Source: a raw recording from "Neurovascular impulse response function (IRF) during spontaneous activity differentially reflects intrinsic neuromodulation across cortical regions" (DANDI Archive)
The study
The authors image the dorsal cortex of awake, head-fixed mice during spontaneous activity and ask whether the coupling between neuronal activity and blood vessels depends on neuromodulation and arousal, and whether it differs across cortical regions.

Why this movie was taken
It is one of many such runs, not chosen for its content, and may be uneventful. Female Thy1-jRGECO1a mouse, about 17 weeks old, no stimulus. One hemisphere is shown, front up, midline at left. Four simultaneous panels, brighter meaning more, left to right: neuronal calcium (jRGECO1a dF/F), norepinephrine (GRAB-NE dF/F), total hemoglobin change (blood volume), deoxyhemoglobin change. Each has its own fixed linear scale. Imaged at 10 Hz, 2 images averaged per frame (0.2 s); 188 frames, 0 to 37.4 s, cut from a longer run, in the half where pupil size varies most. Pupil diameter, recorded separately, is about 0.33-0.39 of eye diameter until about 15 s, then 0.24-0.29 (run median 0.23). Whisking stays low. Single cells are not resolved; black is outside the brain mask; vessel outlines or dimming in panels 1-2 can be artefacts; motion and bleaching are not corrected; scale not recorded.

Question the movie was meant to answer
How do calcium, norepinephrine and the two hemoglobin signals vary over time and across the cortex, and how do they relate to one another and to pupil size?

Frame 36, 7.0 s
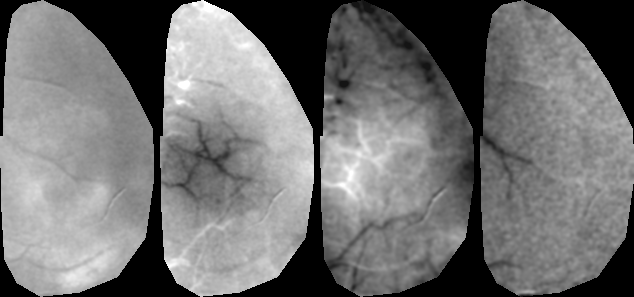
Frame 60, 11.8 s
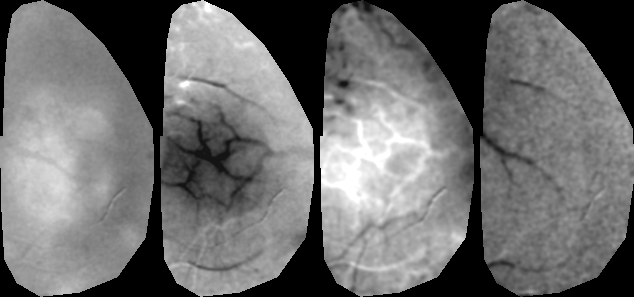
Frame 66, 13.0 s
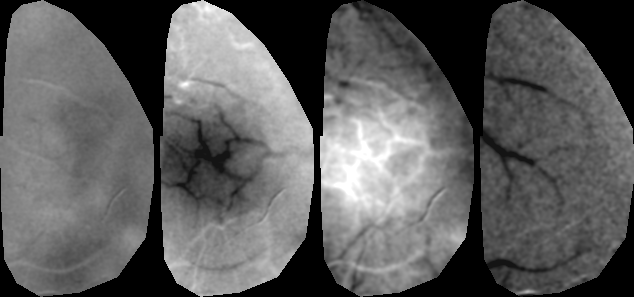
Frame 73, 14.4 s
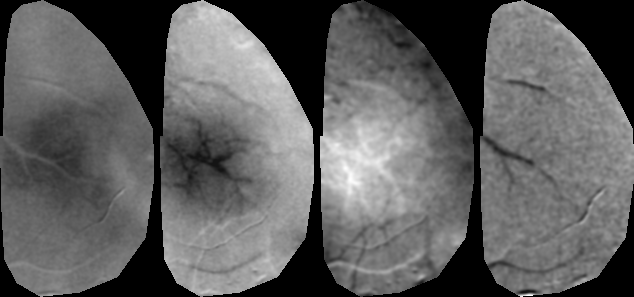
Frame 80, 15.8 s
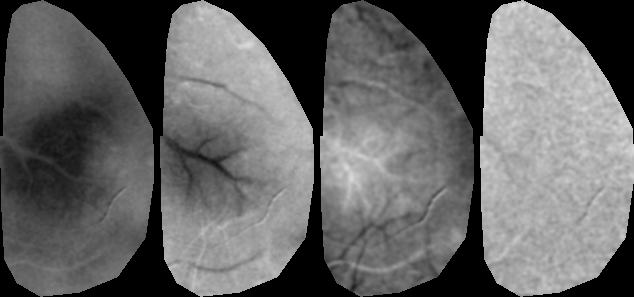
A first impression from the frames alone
A round module is a hole in the activity, then later its strongest site. Seen: at 6.4–7.0 s a darker area, and at 8.4 s a distinct round dark disc, lies within otherwise active cortex; it is still faint at 9.6 s. Around 11.6 s what appears to be the same place is among the brightest, with a sharp lateral edge, and a round patch close by leads at 20.2 and 26.6 s. Inference: a discrete cortical module, perhaps a body-part representation or parietal area, can leave the shared fluctuation and later dominate it. It may be actively inhibited while its neighbours fire. The notes treat this territory as uniform.

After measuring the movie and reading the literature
A small cortical patch lags, then leads
In one recording of one mouse, a small round patch of cortex was slightly less active than its surroundings for a few seconds, once, and later briefly more active than them, while still mostly following the same large shared rhythm.

What speaks against a strong claim comes first: the dark patch was seen once, in one movie; it did not recur in the only other movie of this hemisphere (lowest 11-frame contrast there -0.30); and neither its cause nor its cortical area can be tested with these data.

Within that limit the observation is real. While the pupil is wide, a large central territory is strongly active in calcium. From about 5.4 to 8.4 s a round patch about 19 px across falls behind it, averaging 3.8% dF/F against 4.8% in its ring over the last 2 s. It is below all 8 surrounding sectors and the sign holds for 5 of 5 measurement sizes. When each site picks its own darkest 2 s, 5 of 316 overlapping sites are as deep, but among 259 with a surround above 3% only this one is. That last criterion was added after seeing the data. At 11.6, 20.2 and 26.6 s the same place exceeds its ring by about 1%, with 74-100% of the dark footprint covered; the 11.6 s value is not unusual.

The first reader's wording was too strong. The patch stays well above baseline and shares most of its signal with its ring (r 0.99 overall, 0.91 in the active epoch). At 9 s a bright crescent makes most of the contrast, and at 11.6 s the peak is off-centre. Swinging both ways is common here, at 79 of 561 overlapping sites.

An artefact is unlikely. Local blood volume is equal in the dark and 11.6 s bright states, one crude motion proxy is unrelated, and fixed gain cannot change sign. The patch's calcium contrast is followed about 0.8 s later by a same-sign blood-volume contrast in 2 of 2 stretches, beyond most mismatched sites and all circular shifts. This points to neurons without proving it.

Evidence that it is a unit is mixed. A compact component sits there with the dark epoch removed, and 1 of 1 other run of this hemisphere lights up there with a matching component. But that run's component is only weakly low in the dark epoch, and the seed map is less reproducible than most.

Inhibition is untested, and parietal identity is inferred from position. The nearest opened paper, PMC10174627, already describes about 115 repeatable spontaneous domains per hemisphere. What is left is one example of a domain briefly lagging an active surround. The source abstract does not mention it; its full paper was not found.

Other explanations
1. Neighbour geometry, bright flanks and passing fronts making a fixed place look dark or bright (about 30% as contributor, about 12% as whole cause). For: flanks near (36,187) and (94,193), crescent at 8.8-9.6 s, larger bright footprints; dark contrast uneven around the disc, -0.35 to -1.77 by sector. Against as whole cause: below 8 of 8 sectors; compact component in both runs.
2. Hemoglobin or vessel artefact (about 8%). Against: local total-hemoglobin contrast 0.239 uM when dark and 0.241 uM at 11.6 s, zero-lag r 0.05 in 0-13 s, while calcium contrast changes by about 2%. For: a vessel branch end lies beside the disc and the overall zero-lag r is -0.45, which I attribute to the state change near 13 s; raw fluorescence is not available.
3. Uneven expression or gain (about 3%). Against: sign changes within the same active state; no clipped pixels.
4. Motion (about 2%). Against: one crude proxy, r=0.08; the disc shows no paired edges.
5. Active local inhibition as the cause of the dip: cannot be tested here; weaker drive to the patch predicts the same picture.

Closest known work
Nearest: PMC10174627 (opened, passages). ICA of spontaneous wide-field calcium gives about 115 domains per mouse hemisphere, similar across recordings of one animal. Same: compact, repeatable, partly independent domain. Left as new: one example of a domain dipping about 1% below a still-active surround for about 4 s and later exceeding it; the passages read do not describe this.
PMC13537763 (opened, passages): medial parietal modules A and AM, about 400-600 um, between trunk S1 and visual areas; A shares fluctuations with S1. Possible identity; two-photon in tasks, and no area map here.
PMC5883328 (opened, passages): arousal raises some sensory areas and lowers others. Whole areas, voltage, locomotion and pupil.
PMC11177117 (opened, passages): imaging and hemoglobin correction method.
PMC7179949 (not opened; abstract): localized components in wide-field data.

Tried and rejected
Came out against, or not usable: dark state in the other run (-0.30); projection of that run's component on the dark epoch (weak); seed-map reproducibility (below most sites); ICA with 10 or 15 components (not isolated in both); uniqueness of the reversal (79 of 561 sites) and of the dip depth (5 of 316, before requiring an active surround). The active-surround criterion was added after seeing the data.
Artefact checks negative: motion proxy, clipping, zero-lag hemoglobin.
Could not be run: area map, physical scale, uncorrected fluorescence, inhibitory-cell imaging, the full run.
Could the display have produced it? The panels have 1 px smoothing (1.5 px for hemoglobin), 2-image averaging and 8-bit scaling; none creates a 19 px disc lasting many frames (inference). Subtracting a local surround can create apparent spots beside bright ones, which is why plain dF/F and 8 sectors were compared. dF/F is relative to an unknown baseline, so "less active" is relative. The 37 s excerpt prevents counting how often the dip occurs. First ICA picture was blank and was redone.

